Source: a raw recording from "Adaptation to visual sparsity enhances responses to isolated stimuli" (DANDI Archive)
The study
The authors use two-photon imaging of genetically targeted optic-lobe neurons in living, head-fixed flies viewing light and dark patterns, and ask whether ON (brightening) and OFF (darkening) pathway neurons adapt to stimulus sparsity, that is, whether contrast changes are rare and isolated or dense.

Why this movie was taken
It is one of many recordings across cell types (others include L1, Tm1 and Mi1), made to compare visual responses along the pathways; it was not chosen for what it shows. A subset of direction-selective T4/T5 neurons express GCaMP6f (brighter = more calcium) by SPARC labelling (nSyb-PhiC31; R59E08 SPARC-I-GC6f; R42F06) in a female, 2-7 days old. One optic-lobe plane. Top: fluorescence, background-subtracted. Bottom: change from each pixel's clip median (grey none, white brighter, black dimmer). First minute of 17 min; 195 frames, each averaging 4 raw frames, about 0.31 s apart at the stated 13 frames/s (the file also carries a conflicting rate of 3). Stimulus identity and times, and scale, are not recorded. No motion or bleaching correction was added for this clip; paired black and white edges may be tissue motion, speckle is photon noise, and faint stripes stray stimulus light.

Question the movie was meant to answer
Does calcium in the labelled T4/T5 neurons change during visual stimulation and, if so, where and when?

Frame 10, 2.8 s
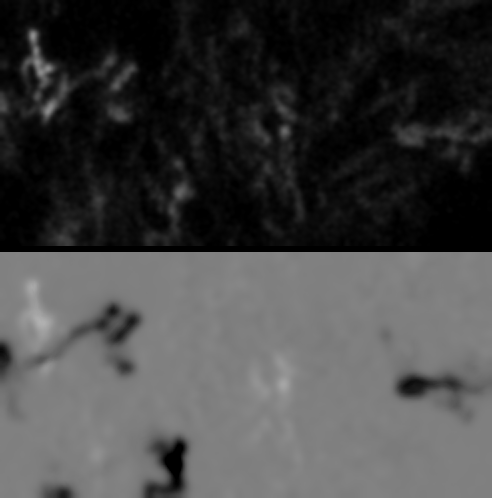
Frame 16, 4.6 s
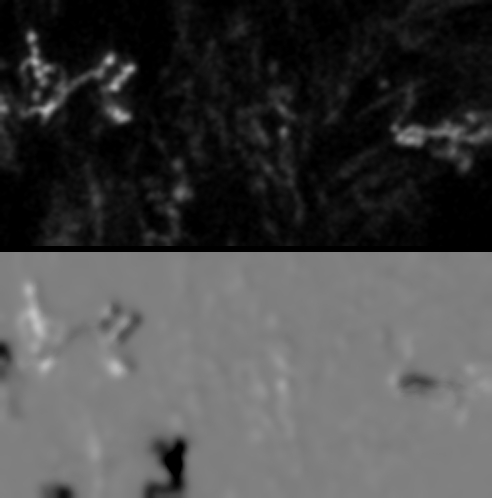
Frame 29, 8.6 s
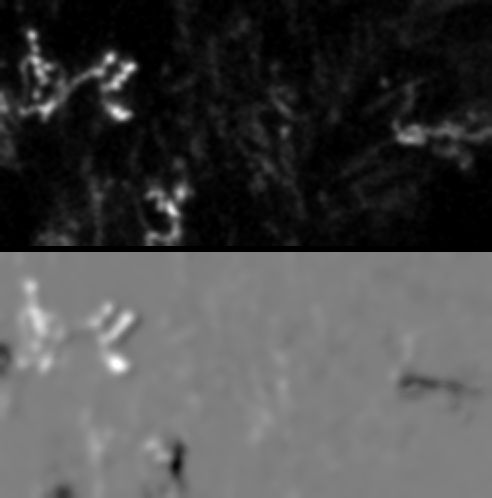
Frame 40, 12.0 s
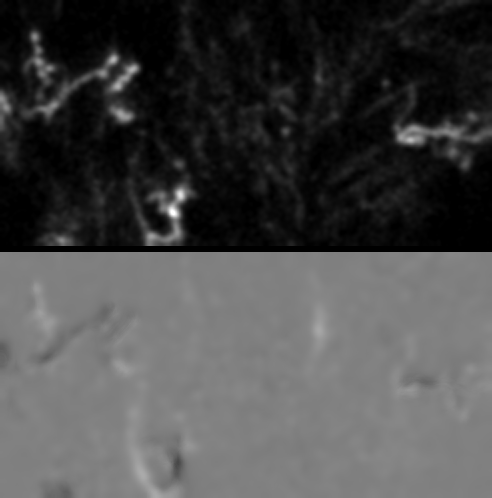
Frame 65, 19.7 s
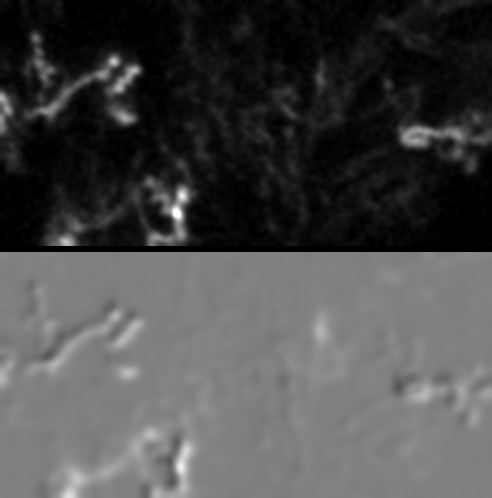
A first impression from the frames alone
Bead leads and the neighbouring streak follows in every paired flare, although the long branch's rank changes. Seen: the bead peaks before the knob-facing streak in four episodes: about 0.6 then 1.5 s, 25.5 then 26.2 s (streak still visible at 26.8-27.1 s), 28.9 then 29.2 s, and 46.5 then 47.4 s. The lag varies from about 0.3 to 0.9 s. The streak can also flare without the bead (13.2 s). The notes stress only that the long branch changes rank. Inference: two separate cells in adjacent columns that share a preferred direction would keep this order, because only edges moving one way drive them. If both followed any flicker, the order should sometimes reverse. Changing lags could reflect different edge speeds. Four episodes are few.

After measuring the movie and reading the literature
Two flaring neurites: fixed order not established
In a fly's motion-sensing tissue one nerve fibre clearly brightens before its neighbour in two of five joint flares, but the other three are ties or change order with the way timing is measured, so a fixed leader is not established.

What the claim most needs could not be done: the stimulus log, the remaining 16 minutes, direction tuning and a traced stack are missing. So neither a fixed order nor its cause can be settled here.

The middle cluster holds fine processes of sparsely labelled T4/T5 cells. The claim is that a round bead always flares before a neighbouring streak, as two same-tuned cells would if only edges moving one way drove them.

The flares are real and separate. They reach z 10-27 after correcting shifts of about 2 displayed pixels, and raw traces agree. At 46 s the bead is bright for three frames while the streak is at baseline; at 13.2 s the streak flares alone. Spread along one fibre is unlikely.

The order is secure in 2 of 5 joint flares: peaks at 84 then 86, and 152 then 155, by every criterion. Three are ambiguous. At 0 s the largest peaks are bead-first (3, 6), but the streak has an earlier peak at frame 2 and is faintly up at frame 1. At 29 s the bead blip is barely above noise and the verdict flips between peak and threshold. At 3.1 s, a flare left off the list, both peak in one frame.

Counts as bead-first/tie/streak-first are 4/1/0 by largest peak, 2/3/0 by half-rise, 2/1/2 by threshold and 2/0/3 by centroid. The first favours the reader, and so does the pooled cross-correlation, which beats every circular shift, though removing one episode more than halves it. "Every paired flare" is too strong, but I found no reversal that survives all criteria.

Processing matters. Four raw frames are averaged, so true lags under about 0.15-0.3 s can look like ties. The excerpt holds five episodes, and its first second catches settling focus and perhaps stimulus onset. One plane with smoothing cannot show whether bead and streak are two cells. None of this explains away the two secure lags.

The simplest account, inferred, is separate cells with different receptive fields or tuning, met by changing stimuli (65%). Other branches change rank: the long branch precedes the bead at 25 s and follows it at 46 s. Same-tuned cells remain possible (20%).

In three other movies, one-way order between neighbouring sites was no commoner than chance, but T4/T5 power was low and this pair cannot be repeated.

The record does not mention such an order; the paper was not found. The nearest paper opened, PMC13211874, separates T4/T5 terminals by moving edges but, in the passages read, does not test pair order. With direction subtypes and retinotopy known (PMC5582866), a confirmed order would be ordinary. Nothing new is established.

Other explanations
1. Two same-tuned cells driven by edges moving one way (the reader's reading), not excluded, about 20%. For: peak order 4/1/0, pooled lead, secure lags of 2 and 3 frames. A tie at frame 11 could be a fast edge. Against: streak activity before the bead at frames 1 and 94 by threshold; streak alone at 44. At 20 deg/s (another lab's T4/T5 stimulus; speed here unknown) 0.6-0.9 s is about 12-18 deg, more than one column of roughly 5 deg, so strictly adjacent columns fit only slower motion. Needed tests, none possible here: stimulus log, full 17 min, tuning, tracing.

2. Slower kinetics of the streak cell under a common stimulus, about 7%. For: streak follows in the secure flares. Against: equal peaks at frame 11, streak alone at 44.

3. One neurite with spreading signal, about 4%. Against: bead at z 12-16 for three frames with streak at noise, and streak alone.

4. Motion, focus, neuropil or processing, about 4%. Central shifts reach about 2 displayed px, sites are about 22 px apart, raw and registered traces agree. Against dismissing it: the wider neuropil control rises to z 7.2 at times and 5.2-5.4 at frames 85 and 150, and focus or position was settling at 0 s. It cannot readily make the separate z 10-27 flares.

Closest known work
Nearest: PMC13211874 (passages opened). T4/T5 terminals are separated by responses to ON and OFF edges in four directions at 20 deg/s. Same: T4/T5 calcium told apart by tuning. Different: known stimulus; no pairwise order in the passages read.
PMC5582866 (passages opened): T4/T5 subtypes for four directions, retinotopic columns. Explains different activation times; no pairwise lag in the passages read.
PMC5047565 (passages opened): terminal regions for diagonal motion; spatial, not order.
PMC8371135 (passages opened): T5 inputs and receptive fields; not paired timing.
Left as new: nothing established. A confirmed order in this pair would follow from retinotopy and direction selectivity.

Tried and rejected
My first draft said the order reverses (2 bead-first, 2 streak-first, 1 tie). A check showed that this depends on a low threshold: at 0 s it becomes a tie at z 5-8, and at 29 s peak order is the opposite. Withdrawn. The first draft also said a nearby control stays near baseline; true of the small gap ROI (dF/F up to 0.37 in the episodes), not of the wider neuropil ROI (z up to 7.2). The first registration script failed and was replaced. Crosstalk tested and rejected. The circular-shift result favours a bead lead but rests on few large events; leaving out 25 s lowers it from 1.27 to 0.52. Both halves of the streak respond at frames 2, 6 and 44, so two cells within it were not seen. Generic order test: nothing above chance, low power; its synthetic control used ideal events.

